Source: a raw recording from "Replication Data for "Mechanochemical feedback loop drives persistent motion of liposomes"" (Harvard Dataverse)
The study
The authors mix purified E. coli MinD, an ATPase that binds membranes with ATP, and MinE, which stimulates its ATP hydrolysis and release, with cell-sized liposomes on a negatively charged supported lipid bilayer. There are no cells. Recordings vary buffer salts, lipid phase separation and the position of MinE's tag.

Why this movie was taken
It is one of many recordings, often cropped around single liposomes; this one has MinD plus MinE-His. Buffer is not recorded (probably 5 mM MgCl2, 150 mM KCl). Confocal, seen from above; plane or projection unknown. Panels (identities inferred): top left MinE (green), top right MinD (magenta), bottom left lipid dye (red), bottom right merge. The paper's default labels are Atto488-MinE, mCherry-MinD and Atto655-PE, the last in both bilayer and liposomes. 156 frames, about 100 s apart on average, over about 257 min; stamps are taken to be seconds, and "EGFP" is only a channel name. Scale bar 5 µm. Time of protein addition is unknown. Authors' rendering; panels rearranged, enlarged and gamma-adjusted.

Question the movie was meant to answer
Where do MinD and MinE signals appear over time relative to the liposome and its surroundings, and does the liposome change?

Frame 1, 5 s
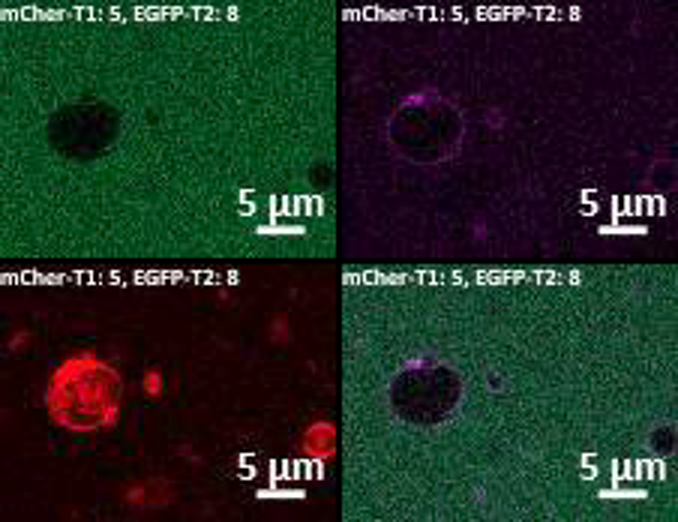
This is a cell-free Min system: purified MinD and MinE around a lipid vesicle about 7 µm across, on a negatively charged supported bilayer. From other work, ATP-bound MinD dimerises and inserts its amphipathic helices into anionic membrane, then recruits more MinD and MinE. MinE triggers ATP hydrolysis, MinD falls off and reloads with ATP in solution, and this cycle can generate waves or oscillations. The recording asks where the two proteins settle over hours, on the liposome or around it, and whether the liposome changes. At roughly 100 s per frame, oscillations with periods of about a minute would not be followed.

At this point the proteins are mostly in solution. MinE fills the surroundings evenly, shows no rim on the liposome and is excluded from its lumen, so the reaction is fuelled from outside. MinD marks the liposome's outline faintly, with a stronger patch at one edge. The lipid dye is also bright there, so that patch may reflect extra attached membrane rather than denser MinD binding. The liposome is round but contains internal membranes, probably nested vesicles, and smaller vesicles lie nearby. No Min pattern is visible around it, although this plane may lie above the supported bilayer.

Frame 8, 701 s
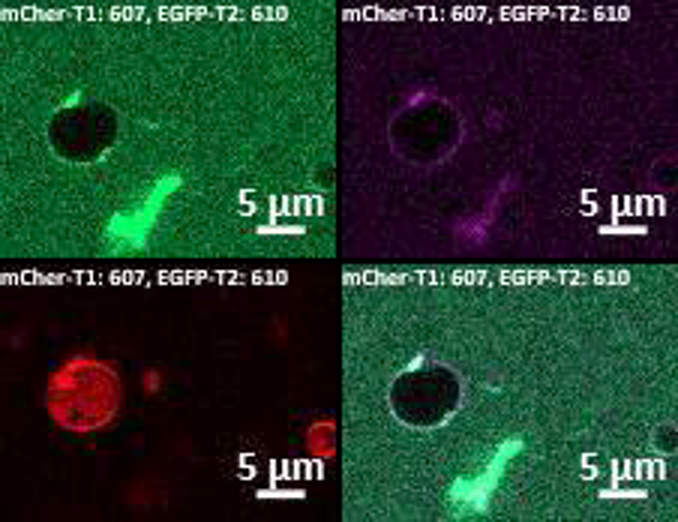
MinE is now collecting on the liposome, at the spot where MinD already marked the edge. It appears there faintly by about 140 s on the movie's clock and strengthens to 607 s, when the patch juts outward; a weaker MinE arc forms on the opposite edge from about 300 s. MinD and lipid dye do not rise in step at the patch, so extra membrane alone cannot explain the MinE gain. Membrane-bound MinD probably recruits MinE, which then accumulates locally, perhaps with the His tag helping it stick.

Between 507 and 607 s, a branched body about 10 µm long, rich in MinE with weaker MinD, appears beside the liposome. It has no matching lipid signal, so it is probably a protein assembly rather than a vesicle. Its abrupt arrival suits drifting or settling from solution, but rapid assembly in place is possible.

The liposome stays round and about the same size, while its internal membranes rearrange.

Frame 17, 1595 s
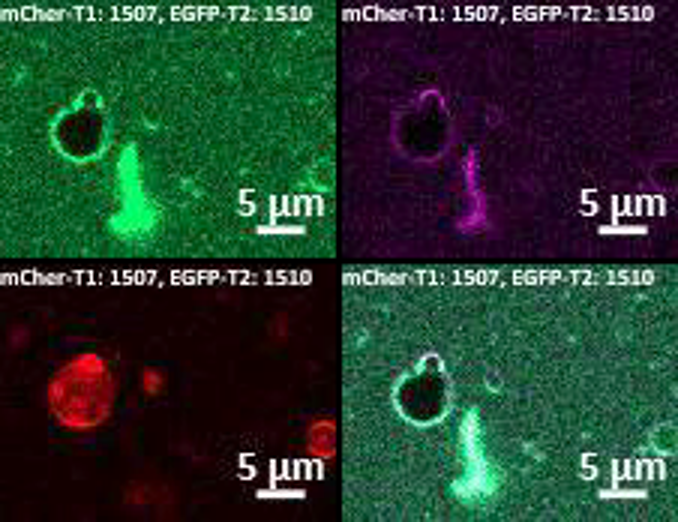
MinE has spread from the first patch into a rim around the whole liposome, and the membrane is deforming where that patch was. The rim is nearly continuous by about 1100 s on the movie's clock and strongest at 1507 s. It also thickens inward: the MinE-free area narrows from about 6.5 to 4.5 µm while the lipid outline loses only about 0.5 µm, so MinE is probably growing in along the liposome's underside, next to the bilayer, more than the liposome is shrinking. MinD still outlines the membrane, so it probably recruits MinE, although the His tag could contribute.

At the patch, a bulge with a dark lumen is visible by about 1100 s and grows to roughly 2 µm, making the liposome pear-shaped. MinD is densest over its cap, whereas MinE also lines the junction with the main body. The Min proteins may be bending or tensing the membrane, but a nested or attached vesicle being pushed outward would look similar.

The branched body swings upright by about 900 s, then stays put while its MinD signal rises, consistent with continued MinD binding to the assembly. MinE also appears on a neighbouring vesicle and in scattered puncta, so accumulation is not unique to this liposome.

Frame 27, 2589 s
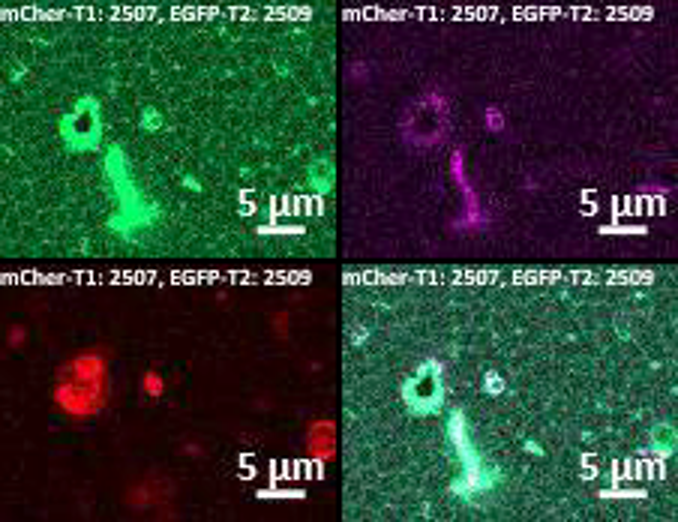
MinE is closing inward across the liposome's underside, and a MinE pattern is starting to form on the surrounding bilayer. Between 1507 and 2507 s on the movie's clock, the MinE-free lumen shrinks from about 4.5 to between 1 and 1.5 µm as the rim thickens, while the lipid outline narrows by only about 1 µm. The proteins are probably filling the narrow contact zone and beginning to raise the liposome, so that this level cuts a smaller part of it. Loss of enclosed fluid could also shrink the section, but nothing here measures volume.

MinD loses its crisp rim, becoming a weak, granular halo that reaches beyond the MinE shell, as expected if the widest part of the liposome now lies above this level. The MinE gain is therefore not matched by MinD, and MinE may be held partly by other contacts, such as its tag. The bulge persists as a second, lipid-rich lobe.

Across the field, MinE's even background breaks up into a faint, fine honeycomb, with cells about 2 µm across by 2507 s. Quasi-stationary meshes are known from other reconstituted Min systems, where MinD and MinE keep exchanging within the pattern (PMC6803595).

Both proteins now coat the small neighbouring vesicle. The branched body tilts its tip toward the liposome by 2007 s, without obvious growth.

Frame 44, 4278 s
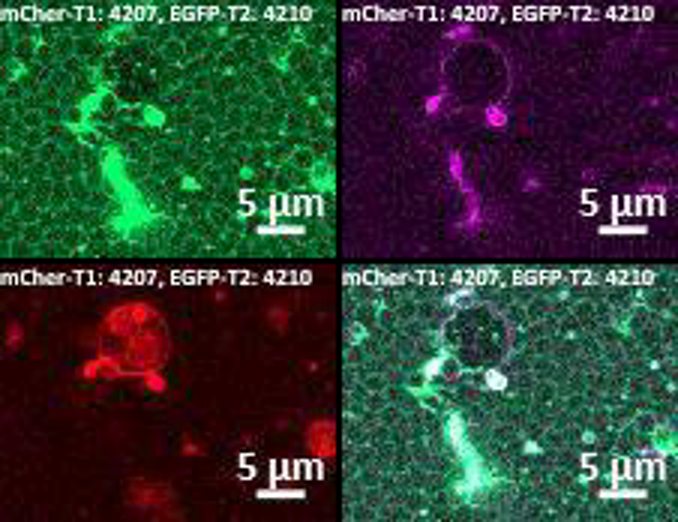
The liposome has probably been lifted on a MinE-rich base and then slipped off it sideways. Until 3907 s on the movie's clock its section keeps shrinking; its two lobes form a figure-of-eight in the lipid signal near 3000 s and merge by about 3400 s. MinE closes over the lumen by about 3300 s and puts out thin strands at the base, while MinD gathers into a dense patch there. Within one 100 s interval, by 4107 s, a round liposome appears about 6 µm away, and by 4207 s it is about 7 µm across, with internal vesicles like the original's, a thin MinD rim, little MinE and a lumen that still excludes MinE. The matching size and contents, and the disappearance of the old section, suggest the same liposome, though height is not shown and a different vesicle drifting in is possible.

It lands beside a second lipid-poor assembly of MinE and MinD, which arrived between about 3600 and 3800 s, much as the branched body had. MinE, MinD and lipid remain at the old site, and a thin lipid strand carrying MinE links it to the small, Min-coated neighbouring vesicle. This looks like membrane adhering to the Min-rich deposits and being drawn out as the liposome moved.

Meanwhile the MinE honeycomb sharpens across the whole bilayer, with cells still about 2 µm wide. The branched body barely changes.

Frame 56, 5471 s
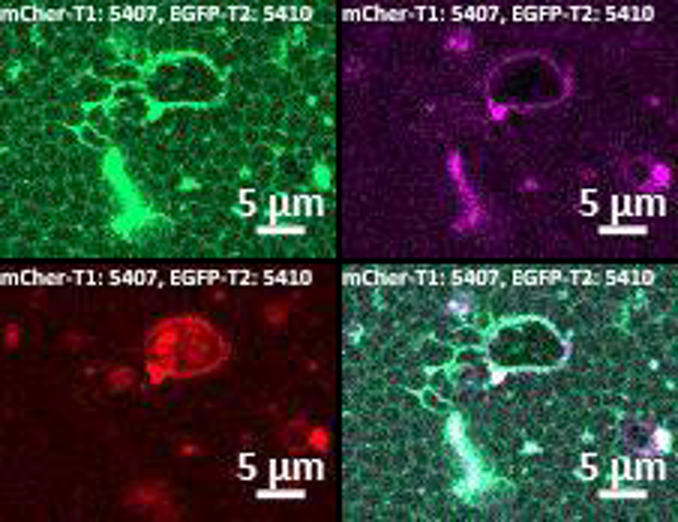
The liposome keeps moving away from its Min-rich deposit, and MinE builds a new collar around its contact edge from the trailing side. It travels between 5 and 6 µm in 1200 s, mostly before 4807 s on the movie's clock, then slows as MinE spreads from the rear, around the flanks and nearly closes at the front. MinD already rimmed the whole membrane, so bound MinD alone does not explain this order; MinE probably extends from the existing assembly along the line where MinD-bearing membrane meets the bilayer. That asymmetry could push or pull the liposome, but drift is not excluded.

Behind it, MinE forms a coarse, open mesh at the vacated site, thicker than the fine honeycomb elsewhere and with little lipid or MinD, so it looks mainly protein-built. The lipid strand breaks or retracts between 4607 and 4807 s, leaving a small lipid remnant with a faint MinD ring. The small Min-coated vesicle stays in place as the liposome slides past, probably anchored.

The liposome flattens into a dome about 8 by 5.5 µm, suggesting adhesion or pressure along one side. Its lumen still excludes MinE, so its membrane remains a barrier.

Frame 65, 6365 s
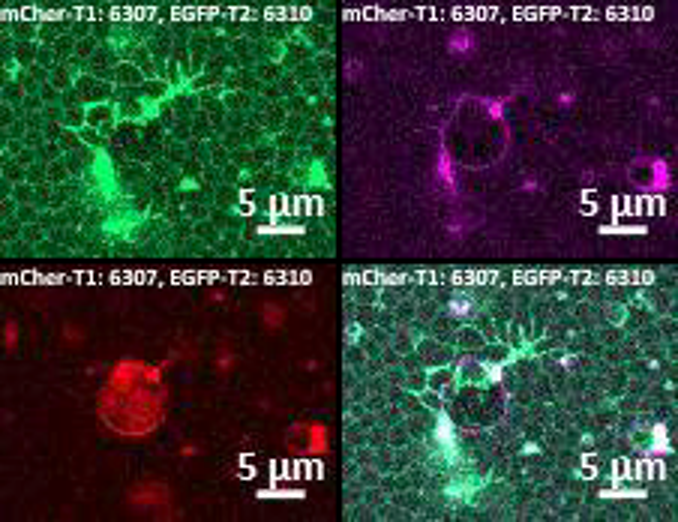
The liposome appears to have repeated its earlier lift-and-hop. From 5407 to 6107 s on the movie's clock, MinE closes inward and sprouts radial strands, while the lipid section shrinks from about 8 to 4 µm and MinD's outline fades. At 6207 s a small MinD ring and lipid already lie at a new spot while lipid still reaches back to the old one; by 6307 s a round liposome about 7 µm across with similar contents lies roughly 7 µm away, with a thin MinD rim and almost no MinE coat. The spiky MinE deposit stays behind, so much of the earlier MinE outline was a substrate-anchored collar rather than a coat. This recovery of size argues against emptying and suggests that MinE builds underneath, wedging the liposome up until it slips to fresh bilayer. Height isn't shown directly.

The small neighbouring vesicle, now a bright MinD- and lipid-rich patch attached to the liposome, hardly moves, so the liposome probably pivoted around it while tethered there. It lands where the earlier lipid remnant lay and against the branched body, whose upper part shifts about 1 µm and whose base loses signal, suggesting it was pushed or lifted.

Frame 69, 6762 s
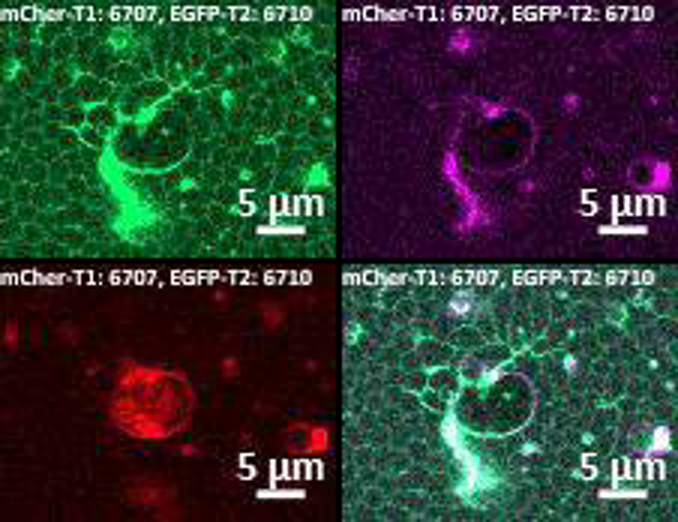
The liposome is being ringed by MinE again, and the new collar starts at its contact with the branched body. From 6407 s on the movie's clock MinE extends along the lower margin, reaching around toward the far side by 6707 s, while the upper far margin stays sparse. MinD already outlined the liposome, so the order again fits MinE spreading from an existing assembly at the membrane-bilayer contact. Meanwhile the liposome shifts about 2 µm away from the body and its section widens from about 7 to 8.5 µm, probably as it settles or spreads on the bilayer; growth cannot be inferred from one plane.

The branched body's base regains MinE and MinD, mostly within 100 s, so it was probably tilted out of plane and sank back rather than being dismantled and rebuilt.

The abandoned MinE deposit thins to a narrow bar with fainter spikes, so MinE probably detaches slowly once the liposome leaves, but it stays dense at the small MinD- and lipid-rich vesicle. That patch still barely moves, consistent with a persistent tether.

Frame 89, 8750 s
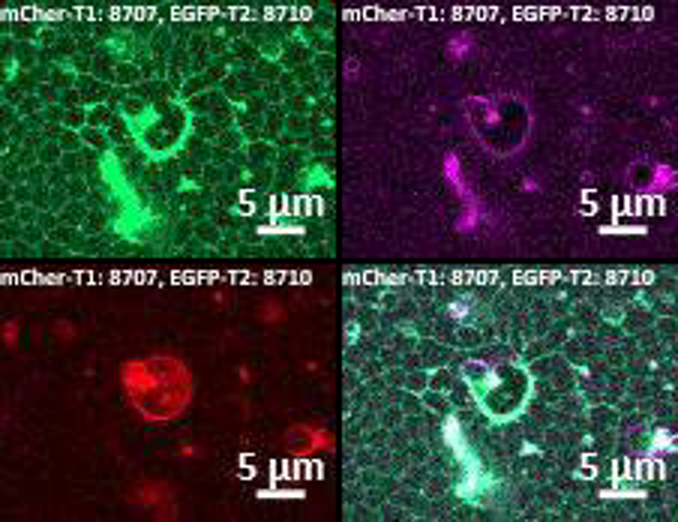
The liposome appears to have begun a third round of MinE encirclement and lift, this time without a hop. MinE extends along the far side until about 7407 s on the movie's clock, then thickens, especially after 8000 s, while the lipid section shrinks from about 8.5 to 7 µm. MinD's rim stays thin, so MinE gain again outpaces MinD. Growth of MinE under the contact edge could be wedging the liposome upward, though one plane cannot show height.

The collar stays open beside the MinD- and lipid-rich patch, where a small MinD-rimmed lobe carries little MinE. MinE does thicken next to the patch, suggesting uneven access or binding.

The liposome's near margin pulls about 2 µm clear of the branched body, which stays put, so MinE no longer depends on contact with it.

Spikes from the previous site fade further, while new ones radiate from the collar into the MinE honeycomb that has covered the bilayer since before the first hop. That honeycomb keeps gaining contrast, with little matching lipid or MinD, so the collar probably draws on, or feeds, the same MinE-rich bilayer pattern.

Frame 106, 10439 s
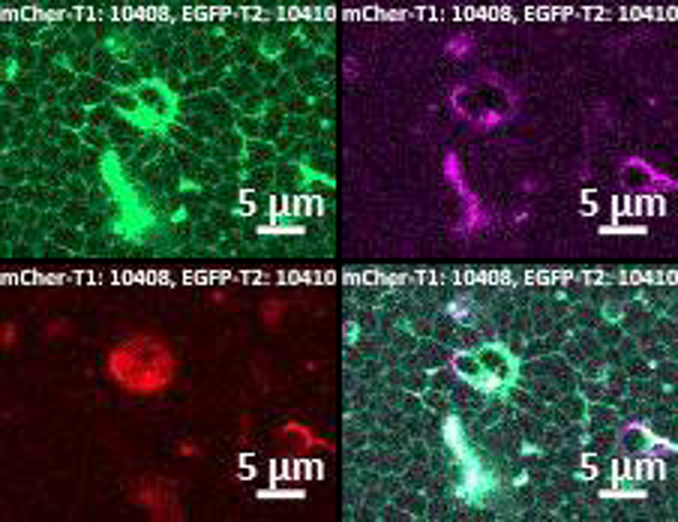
The liposome shifts away from the branched body in small slips rather than a hop, and its MinE collar is remodelled as it goes. Between about 8900 and 9008 s on the movie's clock its MinD-rimmed edge jumps about 1 µm past the patch, taking in the small lobe. It then moves slowly, and after 10108 s slips another 1 µm or so toward the collar's open side, overhanging it with only a thin MinD rim. MinE recedes from the near side, extends along the far side and grows radial spikes. This suggests turnover at the contact edge, with the gap offering least resistance, although drift remains possible.

MinE also closes inward beneath the lipid outline: the area it leaves free narrows by nearly 1 µm, while the lipid section shrinks by about half that. This fits slow loading of the underside and a gradual lift, which one plane cannot prove. The MinD-rich patch stays put while the liposome slides over it, strengthening the case for a substrate tether.

At the field's edge, another vesicle is drawn from a ring into a tapered shape lined by MinD and MinE, probably through adhesion to the Min deposit beside it.

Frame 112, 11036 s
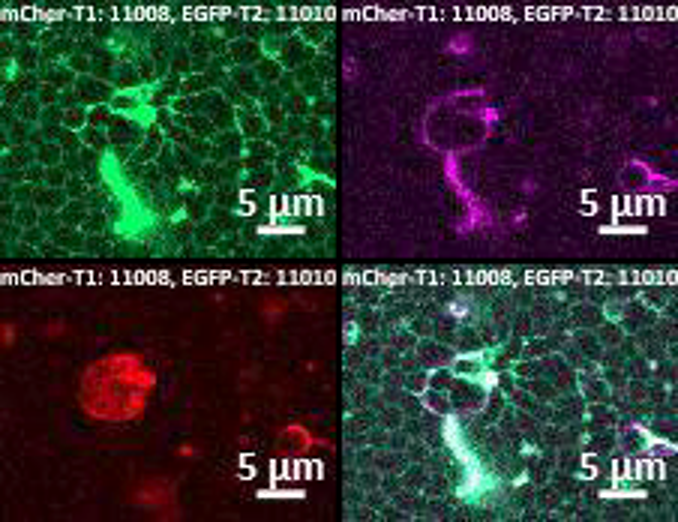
The liposome has apparently completed its third lift-and-hop. Between 10408 and 10908 s on the movie's clock, MinE closes inward into a compact triangular deposit with radial strands. The lipid section shrinks from about 7 to 5.5 µm and MinD's outline contracts with it. By 11008 s the liposome is round again, about 7 µm across with a thin, nearly complete MinD rim and little MinE, and has jumped roughly 2.5 µm, landing against the branched body. Slow narrowing followed by abrupt recovery of size again favours MinE wedging it upward until it slips off, rather than fluid loss, although height remains unseen.

It leaves on the side where MinE was sparse and MinD was exposed, consistent with escape through the weakest part of the collar. The MinD-rich patch stays in place while lipid bulges from the trailing edge onto it, further evidence of a tether that probably shortens the hop. The branched body does not move.

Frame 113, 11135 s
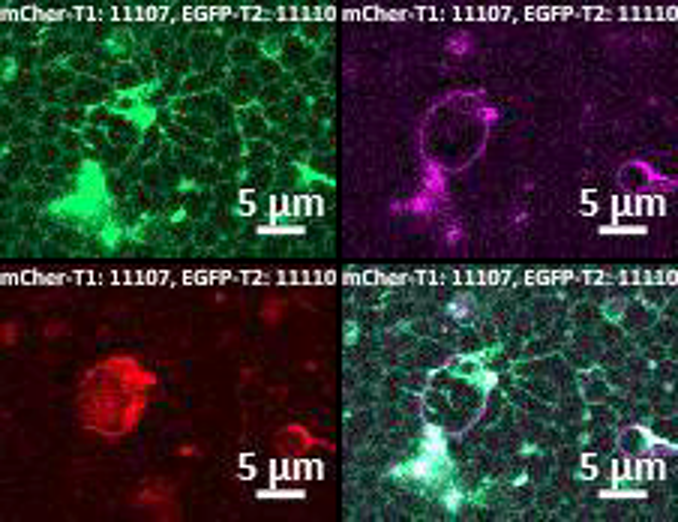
The liposome spreads into the space it has just hopped into, and the branched body gives way. Within one frame, the MinD-lined outline lengthens from about 6.5 to 8 µm toward the body, while its width stays near 7 µm. The body's upper end shifts about 2 µm, its long stalk gives way to a squat, three-armed form, and most signal leaves its old base. MinE and MinD relocate together, so a cohesive assembly probably rolled or pivoted on a weak hold to the bilayer, exposing arms that had been out of plane; 100 s seems short for dismantling and rebuilding. The timing favours a push from the liposome, but spontaneous toppling or flow is possible.

The MinD-rich patch stays fixed, and the lipid tapers toward it, so the membrane is probably stretched between this tether and its new contact. The new front carries MinD but almost no MinE, so the next collar has not yet formed there.

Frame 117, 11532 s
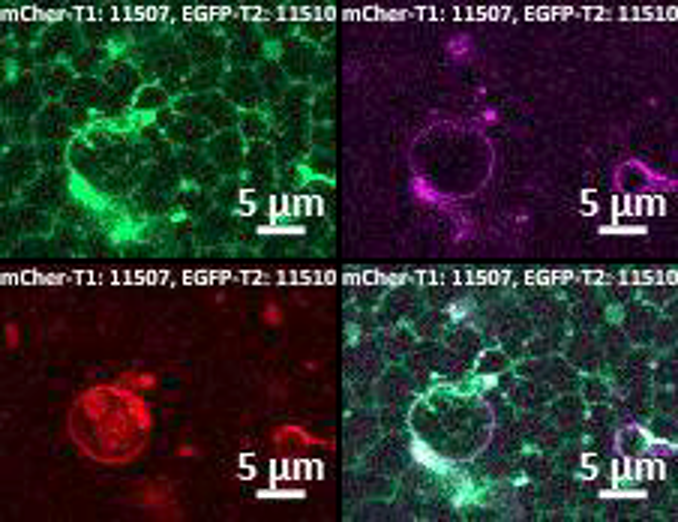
The liposome settles into a rounder footprint while MinE builds the next collar along one flank and the MinE pattern on the whole bilayer coarsens. Between 11107 and 11507 s on the movie's clock, the liposome shifts about 3 µm toward the branched body and its narrow axis widens from about 7 to 8.5 µm, probably as it spreads on the bilayer; one plane cannot show growth. Its taper toward the MinD-rich patch thins to a narrow lipid arm that still reaches its margin, so the tether has probably been stretched rather than released.

By 11408 s MinE runs from the abandoned deposit along the flank, and by 11507 s it meets the body. MinD already rims the whole liposome, yet its opposite side stays nearly MinE-free, again suggesting extension from existing MinE assemblies.

In the surroundings, fine MinE cells give way to larger ones, the spacing rising from about 2.5 to over 4 µm while MinE between the strands dims. Focus looks unchanged, so MinE is probably being redistributed into fewer, longer-spaced strands or lost from solution; the cause is not shown.

The body's broad arm comes and goes, then within the last 100 s the body becomes a crescent moulded to the liposome. MinD relocates with MinE, so the assembly was probably pushed or rolled flat, or adhered along the membrane.

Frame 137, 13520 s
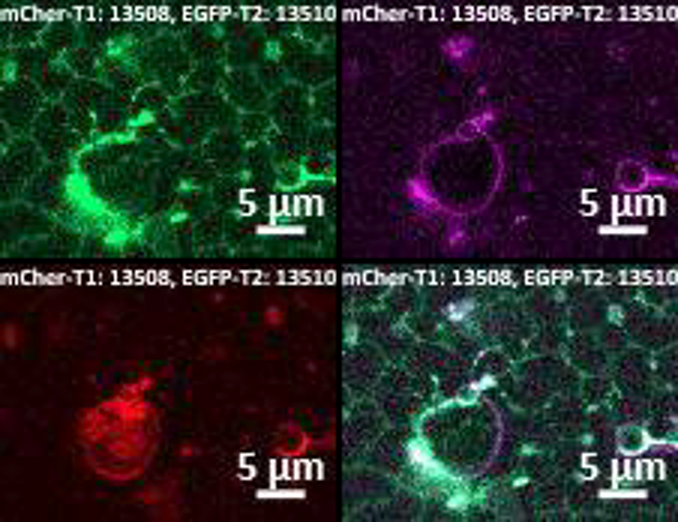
The liposome is being edged toward the open side of its MinE collar while membrane stays caught on the MinD- and lipid-rich patch. Between 11507 and 13508 s on the movie's clock, it creeps about 2 µm with its section near 8.5 µm, so there is no sign yet of another lift. MinE becomes denser in the crescent along the trailing side and its inner edge follows the liposome, but the leading side keeps only MinD. MinE growth at the contact edge is probably crowding the membrane forward, although it could simply fill space left by drift.

The lipid arm from liposome to patch lengthens and stays continuous, with a clear taper by about 13208 s, and by 13508 s a small MinD-rimmed lobe lies between patch and liposome. Membrane is probably being drawn out under tension, so the tether persists.

At the field's edge, the tapered vesicle rounds up on a Min-rich stalk by 11808 s, suggesting that tension there relaxed. The surrounding MinE mesh persists with its coarser cells, about 4 µm apart.

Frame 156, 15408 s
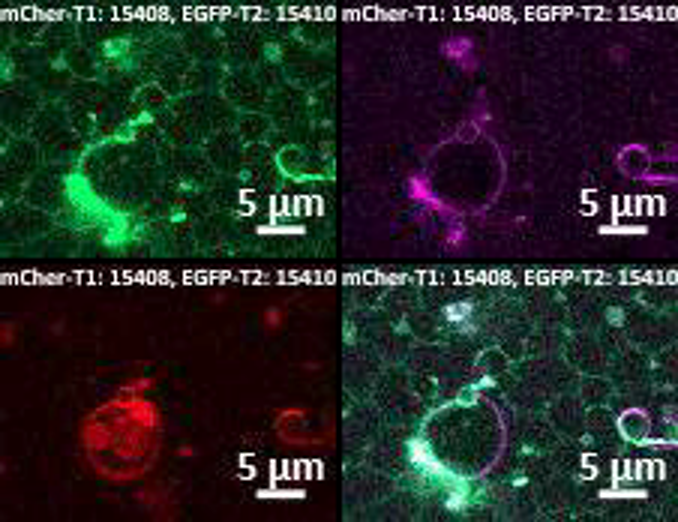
The liposome has stalled: for about 1900 s it barely moves and its section stays near 8.5 µm, with no fourth lift. The MinE collar stays open on the leading side, which carries MinD alone. The trailing crescent gains only a little MinE and does not advance, and the flank nearer the patch, if anything, thins. The dense MinE already there is therefore not enough to drive movement. Adhesion to the bilayer or the tether probably balances any push, and the crowding I proposed gains no support here.

The membrane drawn toward the MinD- and lipid-rich patch has relaxed from an elongated lobe into a round, MinD-rimmed bud about 2 µm across, still touching the liposome. The patch itself loses roughly a quarter of its MinD and some lipid signal from about 14400 s while its MinE barely changes, so membrane may be passing out of it into the bud. Local tension probably eased, though whether the bud's lumen is connected is unclear. Nested vesicles rearrange inside while MinE stays excluded.

At the field's edge, mostly between 14108 and 14508 s on the movie's clock, the small vesicle's Min-rich stalk shifts from its middle to a tangent along one side. MinE and lipid form a hook while MinD still closes the ring, so the vesicle probably rolled or was re-wrapped by adhering membrane.

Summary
MinD, presumably ATP-bound, outlines a vesicle about 7 µm across from the start. MinE, which probably binds that MinD and stimulates its release, begins evenly in solution and gathers on the membrane from about 140 s (movie clock). By 607 s a MinE-rich branched body lies beside the liposome, and by 1507 s MinE rims the liposome, which is bulging. From about 2500 s a fine MinE honeycomb also covers the bilayer. Three times the liposome's section narrows inside closing MinE and reappears round and displaced, leaving a MinE deposit behind: by 4107, about 6307 and 11008 s. The simplest reading is that MinE builds beneath the contact edge and lifts the liposome until it slips, although height is unseen and, for the first event, another vesicle drifting in is possible. At 11107 s the liposome stretches and the branched body gives way; by 11507 s that body is a crescent along its flank and the honeycomb has coarsened. From 13508 to 15408 s the liposome stalls, half-collared by MinE. Its lumen keeps excluding external MinE, so there is no sign of lasting rupture.

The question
Partly answered. MinD is most visible on membranes: the liposome's outline and neighbouring vesicles, plus two lipid-poor assemblies (the branched body and one arriving near 3700 s). MinE is diffuse at 5 s. It later forms these assemblies, one-sided collars and a bilayer-wide mesh, with cells about 2 µm apart before the first hop and about 4 µm after 11400 s, with much less MinD in the mesh. At 15408 s MinE covers the trailing flank while MinD alone marks the leading side. The liposome moves, changes shape and bulges or tapers, ending about 6 µm from its start after a much longer path. One plane, 100 s sampling and no matched ATP-free or MinE-free control leave lifting, cause and any fast oscillations unresolved. Companion recordings with depth, in other buffers, do show MinE beneath a liposome whose width higher up hardly changes.

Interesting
1. Repeated narrowing, recovery and displacement could be slow, Min-powered stepping, with escape through the collar's weak side. Confidence is moderate for the cycle and low for the force. Fast z-stacks, with ATP omitted or replaced by a non-hydrolysable analogue, would test lift and energy dependence.

2. The mesh and collars contain abundant MinE but little visible MinD, and the mesh coarsens across the field in about 500 s around the third hop. Quasi-stationary Min meshes in which the MinD and MinE maxima are separated and both proteins keep exchanging are known (PMC6803595), so this need not be a static MinE deposit; the His tag could still contribute, and a companion with the tag at MinE's other end shows broad shifting bands instead of a mesh over 350 s. The localisation is fairly certain, but its cause is not, since detection sensitivity could differ between labels. Swapping fluorophores, removing the tag, photobleaching recovery and membrane-binding MinE mutants would separate these.

3. The small neighbouring vesicle, present at 5 s and coated by both proteins from about 2500 s, stays nearly fixed as a MinD- and lipid-rich patch while the liposome pivots, tapers toward it and forms a bud beside it (6207–15408 s). It may be a tether, perhaps hemifused with liposome or bilayer. Confidence is high for its identity, moderate for anchoring and low for continuity. Differently dyed liposome and bilayer lipids, bleaching the bud, or laser-cutting the patch would test this.

